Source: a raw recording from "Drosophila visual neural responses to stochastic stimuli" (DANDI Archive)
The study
The authors image neurons of the motion-detection circuit in the optic lobe of living fruit flies by two-photon microscopy during visual stimulation. They alter ion channel expression in single cell types to ask how input timing relates to the speed tuning of the direction-selective T4 (light edges) and T5 (dark edges) cells.

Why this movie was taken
It is one of many recordings in the collection, not chosen for its content. By its label it is a genetic control: a female carrying a slo RNAi transgene with no target cell type. T4 and T5 express GCaMP6f, which brightens as calcium rises. Left panel: fluorescence at fixed contrast. Right panel: dF/F against each pixel's 25th percentile in this clip, from -34.9% (black) to +312.2% (white). The clip covers 0 to 59.69 s in 195 frames, about 0.31 s apart, each averaging 4 raw frames, so faster changes are blurred; times assume the stated 13 Hz. It is the first 780 of 12762 raw frames. The stimulus shown is not stored, and the scale is not recorded. Stripes or uniform flicker are probably stray stimulus light. Stored frames appear motion-corrected, which can leave black margins and jumps; bleaching is uncorrected.

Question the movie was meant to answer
Where and when, if at all, does calcium fluorescence change in T4 and T5 neurons of this control fly during a visual-stimulus session?

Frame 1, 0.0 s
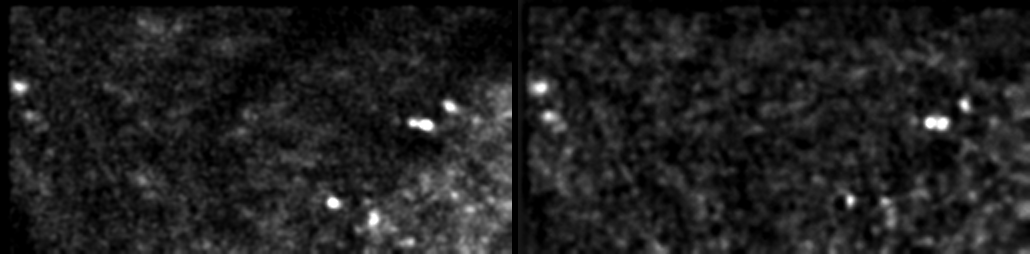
T4 and T5 are the fly's first strongly direction-selective neurons. From other work, T4 dendrites in the medulla compare light-edge inputs from neighbouring points in visual space, and T5 dendrites in the lobula do the same for dark edges. Inputs with different timing make each cell prefer one direction and a range of speeds, and the axons terminate in four lobula plate layers, sorted by direction. Depolarisation opens voltage-gated calcium channels, and GCaMP6f reports the calcium rise. Slo, a calcium-activated potassium channel, can shape such timing, but no cell type is targeted here, so the circuit should work normally.

At the start, most of the labelled tissue is quiet: dF/F is low and grainy, including in the close-up. One corner of the field holds denser fluorescent tissue, yet its dF/F is mostly modest, so its brightness probably reflects more sensor or packed neurites rather than strong activity. A few compact spots along its border and at the opposite edge are well above their own baselines, possibly varicosities or neurites with raised calcium. At least one has a dark spot beside it in dF/F, so slight tissue displacement could also contribute. Later frames must show whether these spots rise and fall in place. The neuropil cannot be assigned securely from this frame.

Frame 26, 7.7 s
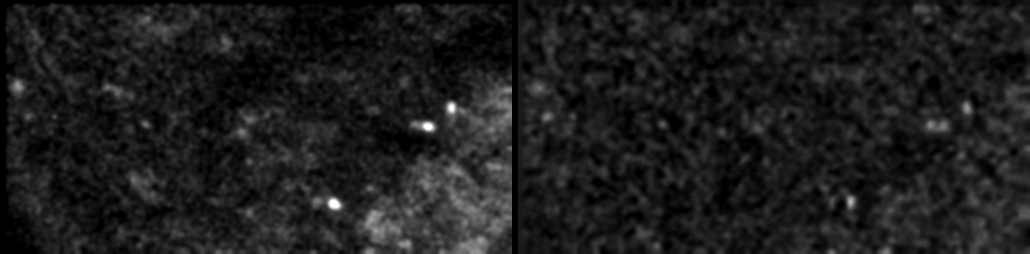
The spots with raised fluorescence fall toward baseline together, while the dense tissue shows no clear wave of activity. The pair at the edge opposite that tissue stays strong until about 2.5 s, drops most by 3.7 to 5.2 s, and is faint by 7.7 s. Beside them, a thin neurite-like strand stands out in dF/F from 0.6 to 2.5 s, then fades, suggesting that the spots may be swellings on or next to such processes.

GCaMP6f normally decays within about a second after a brief calcium rise, so a decline over several seconds is too slow for sensor decay alone. Calcium entry could be tapering off, but spots beside the dense tissue also lose dF/F while remaining bright in raw fluorescence, so bleaching or slow focal drift probably contributes. The background also dims, but as one small step near 3 s of similar size in dark gaps and dense tissue; that looks more like less stray light than bleaching. Nothing here demonstrates a visual response; a return of the same spots would favour calcium signalling.

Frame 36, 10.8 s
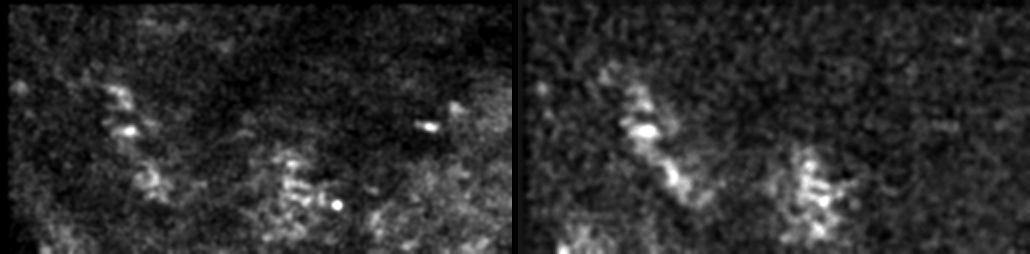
The circuit shows its first strong calcium-like response, and it is already passing between neighbouring T4/T5 processes. Weak patches appear at one field edge by 9.5 to 9.8 s; by 10.5 s a two-lobed patch and a bead near that edge are raised, and by 10.8 s these have given way to an oblique band and a compact patch beside the dense tissue, one step further in. The fast onset fits GCaMP6f reporting calcium entry through voltage-gated channels as successive neurites depolarise. The band could be part of a lobula plate layer, or neurites serving one stretch of visual space; the anatomy cannot decide.

A second, slower change accompanies it: from about 8.5 s fluorescence climbs across the whole field, including gaps without visible neurites. An overall rise like this is probably stray light from a brightening display rather than calcium, but it cannot produce the textured patches. If so, a light edge is a plausible trigger, which would favour T4, since T4 answers brightness increments and T5 decrements (PMC5582866). The dense tissue shows no matching burst, and the earlier spots do not rejoin, weakening their reading as active varicosities.

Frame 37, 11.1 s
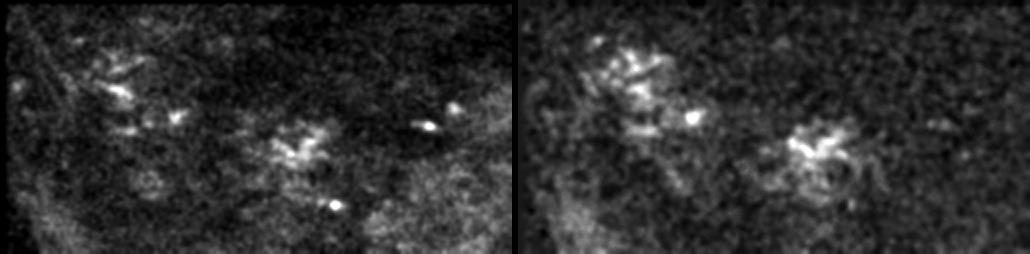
T4/T5 activity is now passing from one set of neurites to the next instead of simply growing or fading. In both groups, the processes that led at 10.8 s have fallen to a weak residual glow, while neighbours further from the field edge where the first patches appeared have become strong. The compact patch now peaks in a branched, beaded row along its advancing side, and the oblique band has given way to a cluster near its far end plus a separate bright spot. The small edge patch has become broader and more diffuse.

The persistent bright spots stay in place, so tissue movement cannot explain this shift. Optic lobe neuropils are retinotopic, so the likeliest cause is a moving edge or bar exciting successive points in visual space, with the residual glow reflecting GCaMP6f decay and calcium clearance. The parallel shift suggests that both groups follow the same motion, possibly in different layers or neuropils.

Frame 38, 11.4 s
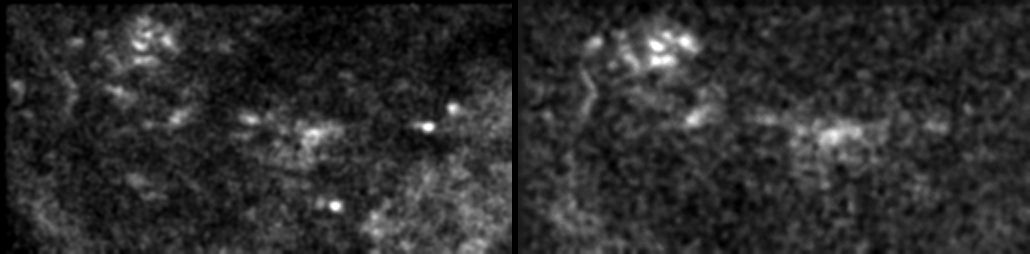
The wave of T4/T5 activity moves on for another step in the same direction, so the sequence now spans four successive frames from 10.5 s, which strengthens the case for a stimulus sweeping across a retinotopic map. In the group farther from the dense tissue, the branched processes that led at 11.1 s have mostly faded, and a tight cluster of beads just beyond them is now strongest. These are probably neurites of neighbouring columns, each depolarising as the edge reaches its part of visual space. Their rapid fall fits brief calcium entry followed by clearance, at roughly the speed GCaMP6f can follow.

The compact patch also advances slightly, but it weakens and spreads into a broader strip, so the two groups no longer match in strength; its cells may be past their peak. One spot in the far group dims almost in place, and the persistent bright spots hold position, arguing against tissue drift. A thin, bent neurite near the field edge stands out more clearly, perhaps a process carrying calcium between arbors.

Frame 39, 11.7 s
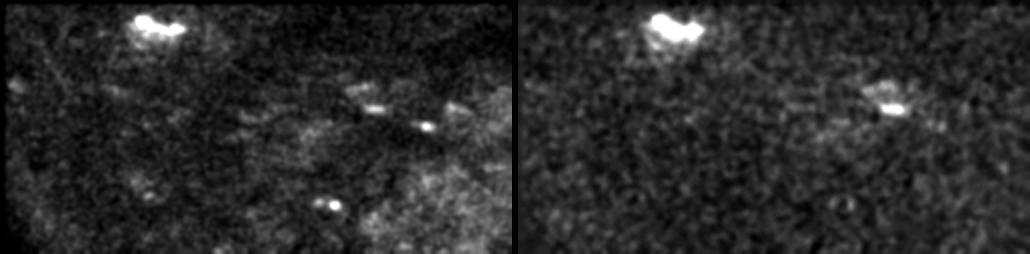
T4/T5 activity continues to travel, but is now concentrated in fewer, more strongly driven processes. In the far group, the loose cluster of beads gives way to a compact, two-lobed patch one step further along the same path, at the field edge opposite the one where the sweep began. Its dF/F reaches the display ceiling, so calcium in these neurites probably rises more than in those before them, or their resting fluorescence is lower; it may be a set of closely packed terminals.

Near the dense tissue, the earlier broad strip has almost faded, and a bright spot with a weaker patch appears beyond it, displaced sideways toward that tissue. The groups therefore share one component of direction, but their paths differ, as separate retinotopic maps could produce. A persistent spot nearby barely moves, so drift is unlikely. The bent neurite also fades within one frame, fitting a brief calcium transient.

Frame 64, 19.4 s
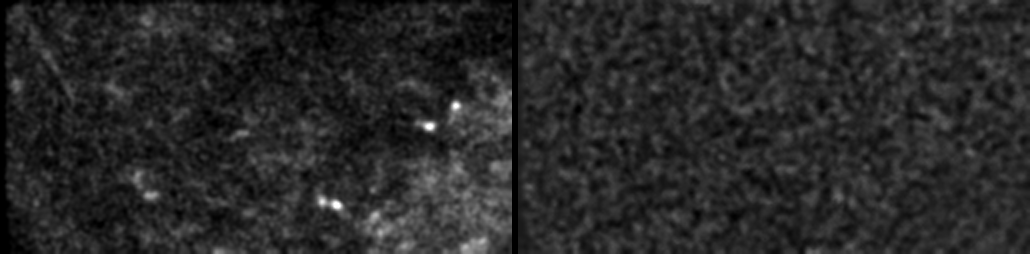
The T4/T5 neurites have returned to rest, although the field as a whole stays brighter than before the sweep. At 12.0 s the two-lobed patch and a few beads near the dense tissue are still raised, and at 12.3 s a faint thin arc glows one step further on in that second group; by 12.9 s all have dropped to the grain of the dF/F panel and stay there through 19.4 s. The wave thus fades along its path rather than stopping dead. The quick loss suggests that calcium entry stopped and that pumps and exchangers cleared the cytosol, with GCaMP6f following. The far patch lay at the field edge, so its wave may have continued out of view.

The raised background is steady from about 12 to 20 s and reaches dark gaps and dense tissue alike by a similar amount, so it is probably stray light from a display left bright, not sustained calcium. If so, these cells responded to the moving change and not to the steady light that followed. The persistent spots remain bright in raw fluorescence with almost no dF/F, so they probably hold much sensor or steadily raised calcium.

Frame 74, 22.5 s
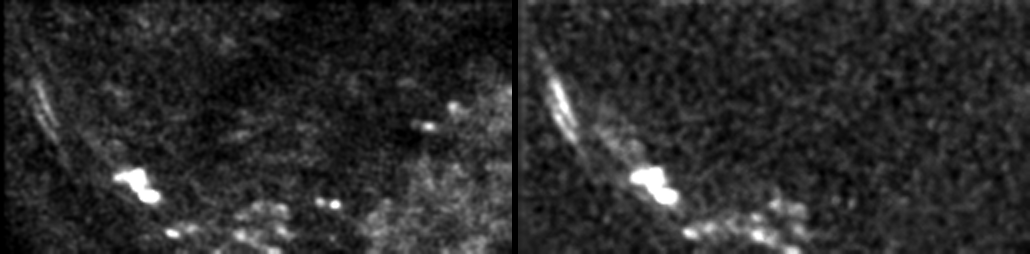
T4/T5 activity returns abruptly after about ten seconds with no response seen. The neurites are still at rest at 21.8 s; at 22.2 s parallel fibres, a two-lobed patch and a strip at the field edge rise weakly, and by 22.5 s several sets have filled with calcium: the two-lobed patch beyond the dF/F ceiling, the pair of axon-like fibres, a faint diffuse strip beside them, and a beaded cluster nearer the dense tissue. The two lobes coincide with swellings already dimly visible at rest, and the persistent spots hold position, so calcium rose in place rather than tissue moving into focus.

Raised calcium in both slender fibres and bead-like swellings suggests depolarisation strong enough to open calcium channels along the processes, perhaps the fibres linking dendrites to lobula plate terminals. The dense tissue again stays flat, so this is probably a second visual stimulus driving a selective subset of cells. The field-wide background began to dim from about 20.5 s, so this stimulus may be a dark edge, which from other work would drive T5 rather than T4 (PMC5582866). The response starts beside the same field edge as the first sweep.

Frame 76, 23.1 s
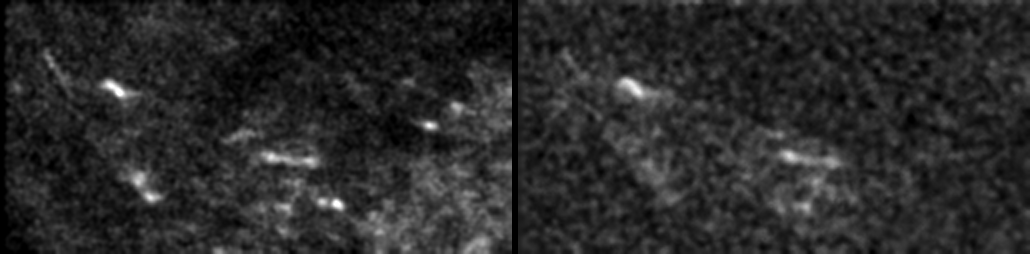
T4/T5 activity passes through successive neurites again, so the second response is also a sweep, and it runs in the same direction as the first. In the group nearer the dense tissue, the beaded cluster at the field edge gives way by 22.8 s to a compact branched set further in, then by 23.1 s to a slender, bar-like process beyond it. The other group advances to the same side: the strip beside the two lobes strengthens while the lobes stay near the dF/F ceiling, then both fade and a short curved process lights up further on. The persistent spots hold position, so tissue drift is unlikely.

Parallel progress fits a moving stimulus crossing two retinotopic arbors. The parallel fibres fade too, and a neighbouring fibre is faintly visible, perhaps because each serves a different column. The lobes lose at least 70% of their rise within one 0.3 s step, between 22.8 and 23.1 s, suggesting brief calcium entry and quick clearance. The leading processes are now weaker than the lobes were, so the response is probably waning.

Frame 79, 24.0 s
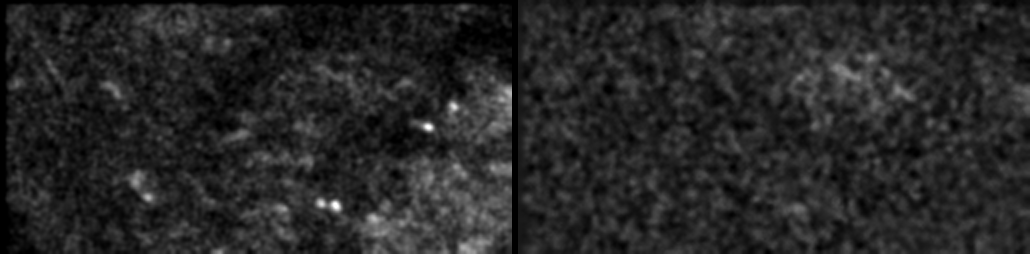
The second sweep is dying out, but in the group nearer the dense tissue, weak activity still reaches new T4/T5 neurites. By 23.4 s the bar-like process and the curved process in the other group have lost most of their calcium signal, consistent with calcium clearance and GCaMP6f decay. At 23.7 s a loose row of faint patches and a short segment appear beyond the bar. By 24.0 s these have faded, and a diffuse strip with fine, thread-like processes glows one step further on in the same direction.

The ordered steps, with the persistent spots nearly in place, still suggest a stimulus crossing a retinotopic map. These cells may be driven more weakly, or their arbors may lie partly outside the focal plane. No successor is clear in the other group, so the two responses no longer run in parallel. A faint spot at the dense tissue's edge at 23.7 s is too weak and brief to interpret, and slight movement could contribute.

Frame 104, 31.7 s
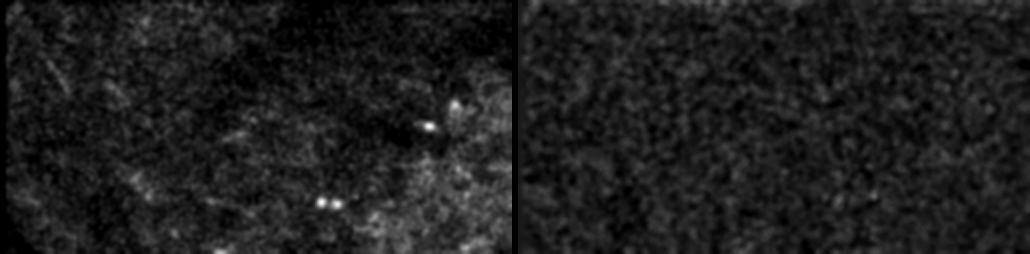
The second sweep travels on weakly before the T4/T5 neurites come to rest. From 24.3 to 24.9 s the diffuse activity near the dense tissue continues in the same direction, ending as a small patch in the field corner above that tissue; by 25.5 s it has sunk into the dF/F grain, and no new sweep appears through 31.7 s. The response may have continued beyond the field.

Over the same seconds the field-wide background falls back to its level before the first sweep and stays low. It had been raised since about 11 s and drops by similar amounts in dark gaps and labelled neurites, so it is probably stray display light going out, not the last out-of-focus activity. The first sweep came as the background rose and the second as it fell, which fits a light edge followed by a dark edge, and hence probably mainly T4 and then T5. Both sweeps have ended in prolonged quiet, whether the background stayed high or low, so these cells seem to answer the change with little sustained calcium signal.

The two-lobed swellings dim and blur somewhat in raw fluorescence, while the persistent spots stay bright. Residual calcium clearing or a small focal shift could explain this; the change is too slight in dF/F to count as a response.

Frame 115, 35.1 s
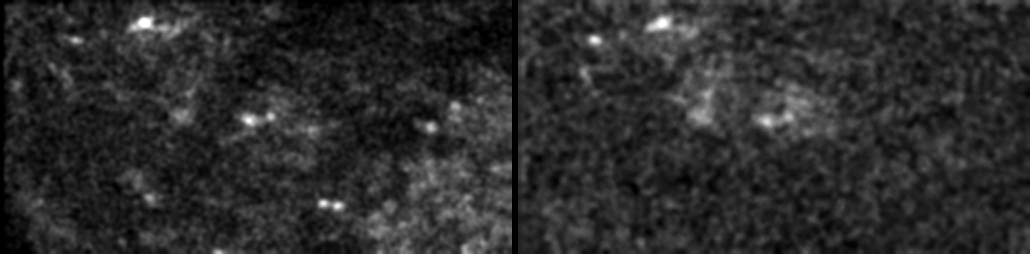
The T4/T5 neurites respond a third time, now in the reverse direction. The spacing is telling: clear activity appeared at about 10.5, 22.2 and now 34.2 s, nearly 12 s apart, which favours repeated stimulus presentations over spontaneous activity. A ring-like patch rises at 34.2 s beside the field edge toward which the first two sweeps travelled, and by 34.5 s a branched band there reaches the dF/F ceiling. At 34.8 s that band fades as patches light up deeper in the field, and by 35.1 s calcium is raised in a beaded pair with a diffuse halo and in a neighbouring diffuse patch. The halos are probably fine arbors around brighter varicosities.

The edge patch that was two-lobed at 11.7 s also brightens again at 34.8 and 35.1 s. The field-wide background climbs with the response, as it did in the first sweep, so this is probably another light edge crossing the map the other way; other T4 subtypes, tuned to another direction, may be responding. The persistent spots hold position and the dense tissue stays flat, so drift or stray light alone cannot explain this handover.

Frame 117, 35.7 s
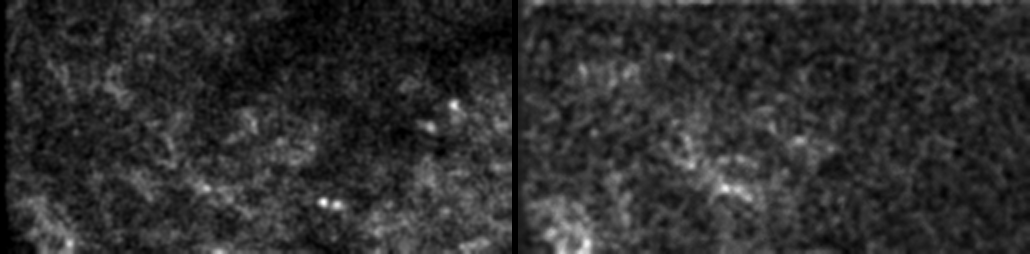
The third response is now resolved as a sweep: T4/T5 activity moves away from the field edge where it began at 34.5 s, through successively deeper neurites. By 35.4 s a compact spot beside the former diffuse patch reaches the dF/F ceiling, while a hooked process and a short segment light up around the beaded pair. By 35.7 s these have largely faded, and a beaded, oblique row is strongest further on, where only a faint arc glowed one frame earlier. This handover fits brief calcium entry in retinotopic neighbours as a stimulus passes.

Meanwhile, neurites in the field corner away from the dense tissue build up over two frames to near the ceiling, probably a second arbor on the same map or a separate layer. The compact spots at the starting edge fade, and weak patches appear deeper. The persistent pair holds position, so lateral drift cannot explain the sequence, although small focal shifts remain possible.

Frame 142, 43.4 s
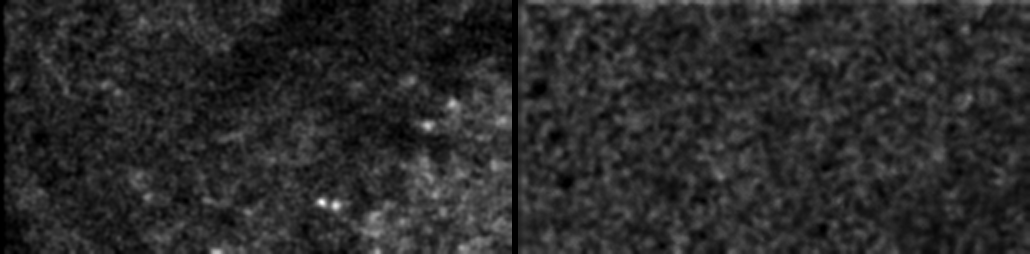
The third response is over, and the T4/T5 neurites have returned to rest for several seconds. It takes one last step at 36.0 s, when a thin strand and a spot near the field edge where the first two sweeps began rise briefly. By 36.9 s the beaded, oblique row and the patches around it have sunk into the dF/F grain. Only the corner group, which was near the ceiling at 35.7 s, keeps a faint glow, and that is gone by 38.2 s. This fits calcium entry ending, then extrusion and GCaMP6f decay, with a slightly longer tail where the signal was strongest or its input ended last.

The field-wide background again stays raised, as after the first sweep, so the display was probably left bright while the neurites fell silent. Slender processes and small swellings remain dimly visible in raw fluorescence without raised dF/F, so the neurites are still in the focal plane and their silence is probably real. The persistent pair dims briefly at 39.4 s and recovers in place, perhaps from a small focal shift.

Three sweeps have now each ended in quiet, supporting discrete stimulus events over ongoing activity. If the roughly 12 s spacing holds, the next response should come near 46 s.

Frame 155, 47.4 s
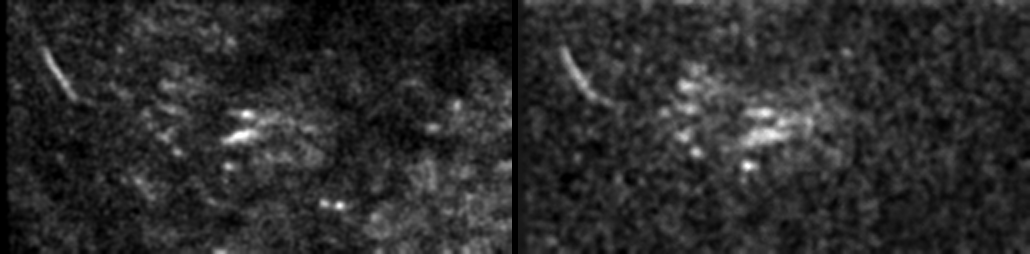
The T4/T5 neurites respond a fourth time, right on the predicted schedule. After quiet through 45.5 s, an arc of neurites at one field edge brightens at 46.2 s, about 12 s after the third onset, which strengthens the case for timed stimulus presentations.

The activity sweeps inward in the same direction as the third response, opposite to the first two. By 46.8 s the arc has faded, and a short oblique process, a compact spot and a neighbouring strip are active just beyond it. At 47.1 s diffuse patches glow further in, and by 47.4 s calcium is high deeper in the field, in two elongated processes with a diffuse halo, probably fine arbors, and in a row of beads beside them. This handover fits a moving stimulus crossing a retinotopic map. The background had begun to dip just before onset, as before the second response, so a dark edge, and hence T5, is the likelier drive; the later course of the background should settle this.

A slender, curved fibre, dimly visible at rest, now brightens along its length, probably an axon carrying depolarisation between arbors. The persistent spots shift or dim slightly, but so small a movement cannot explain this ordered sequence. The dense tissue stays flat.

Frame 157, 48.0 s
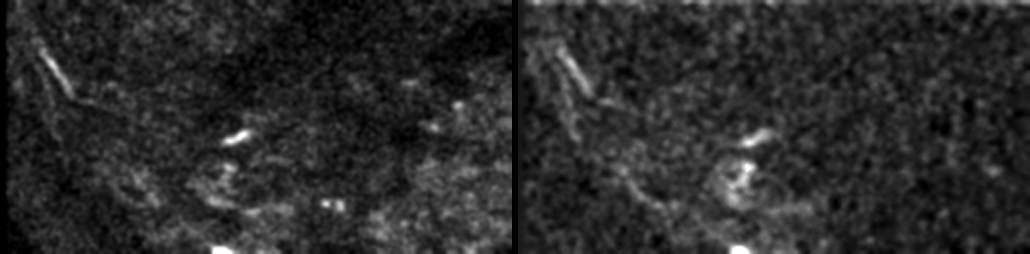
The fourth sweep reaches its strongest point in this plane and moves on, with fibres and arbors handing over together. By 47.7 s the bead row and one of the two elongated processes have faded, while the other process, a branched neurite just beyond it and the curved fibre all reach the dF/F ceiling. By 48.0 s these have dropped, and calcium is raised further on, in thin strands, a faint strip and an intense spot at the field edge.

The fibre and the elongated process peak in the same frame, so they may be the axon and arbor of one cell, or of cells driven together; no continuous link is visible. A parallel fibre, first seen at 47.7 s, is active further along its length at 48.0 s, supporting the idea that neighbouring fibres serve different columns. The diffuse halo at 47.4 s faded while the process beside it rose, so it probably belonged to neighbouring cells rather than to that process's fine arbors. The persistent pair holds position, arguing against drift.

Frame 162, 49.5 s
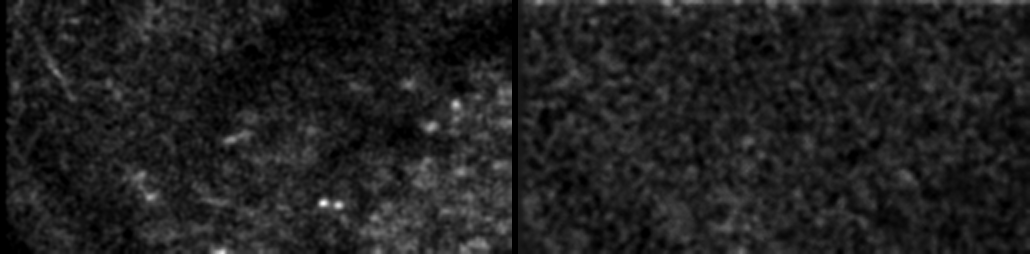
The fourth sweep ends here, with most T4/T5 neurites losing their calcium signal together and only a weak remnant reaching the field edge. The curved fibre, the elongated process and the branched neurite, all still raised at 48.0 s, fall to a faint residue by 48.3 s and are lost in the dF/F grain by 48.6 s. The spot at the field edge fades over 48.3 to 48.9 s, and a small patch beside it rises briefly at 49.2 s, still in the direction of the sweep, before vanishing by 49.5 s. The wave may therefore have left the field.

The field-wide background falls steeply over the same period, from 48.0 s to about 50 s, in dark gaps as well as labelled tissue. That is probably the display going dark, as around the second sweep, and it supports a dark edge and T5 as the likelier source of this response. As the drive passed, calcium channels would close, and extrusion and buffering would clear the cytosol about as fast as GCaMP6f can report.

The fibre and elongated process remain dimly visible at rest, and the persistent pair stays in place, so a loss of focus is unlikely. The strong response lasted about two to two and a half seconds, much like the earlier ones.

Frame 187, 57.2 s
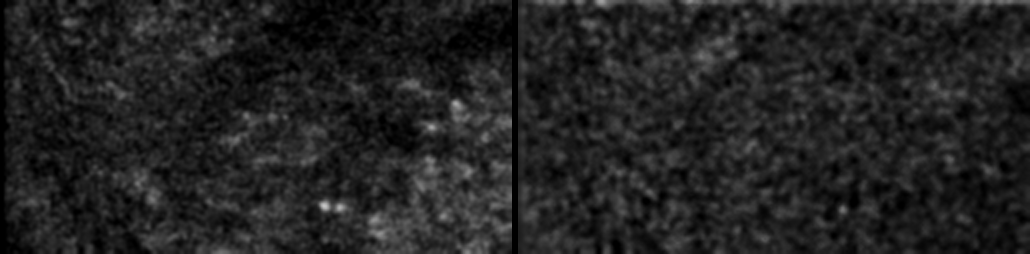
The T4/T5 neurites stay at rest for nearly eight seconds, as they did after the three earlier sweeps, so calcium entry has not resumed at any strength. The quiet again fits a gap between timed stimuli; at about 12 s spacing, the next response would be due near 58 s. The field-wide background stays low at first and then creeps up from about 55 s, probably stray light from a display that is beginning to brighten again.

One weak exception is a small patch of neuropil away from the dense tissue that flickers above its baseline at 54.8 to 55.1, 56.0 to 56.3 and 56.9 to 57.2 s, and falls back in between. Low-level calcium is possible, but each rise is far below any sweep and none is sustained. Meanwhile the curved fibre fades and the elongated process blurs as other fine neurites appear around it. The tissue has therefore probably moved a little in depth, bringing different processes into the plane; this could explain the patch without any neural activity.

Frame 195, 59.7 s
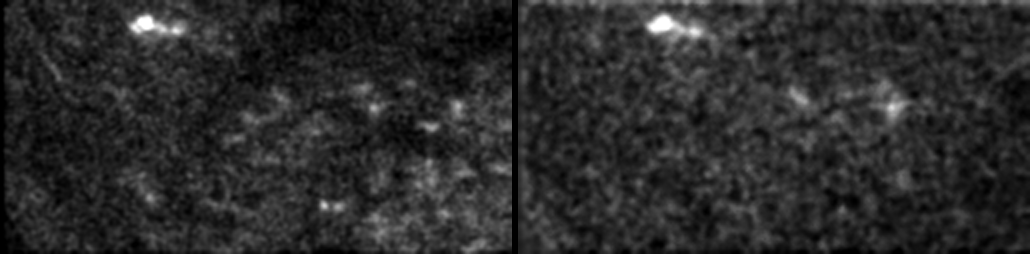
The T4/T5 neurites respond a fifth time, close to the predicted 58 s, so five onsets about 12 s apart make timed stimulus presentations the best explanation. After at most a faint hint at 58.2 s, calcium rises by 58.5 s in two groups near the field edge where the first two sweeps began. By 58.8 s it has moved inward, into a beaded oblique strand and a diffuse patch, probably fine arbors, beside the persistent pair. By 59.4 s both have faded, and two beads and a hooked process are active deeper in. At 59.7 s these give way to a short segment and a compact spot, while the two-lobed patch at the opposite edge, which led at 11.7 s, reaches the dF/F ceiling.

The direction is therefore back to that of the first two sweeps, opposite to the third and fourth. The field-wide background rises at the same time, as in the first and third, so this is probably a light edge moving as in the first sweep, with T4 the likelier source. The persistent pair stays put and the dense tissue shows no burst of its own, arguing against drift. The clip ends before this response decays.

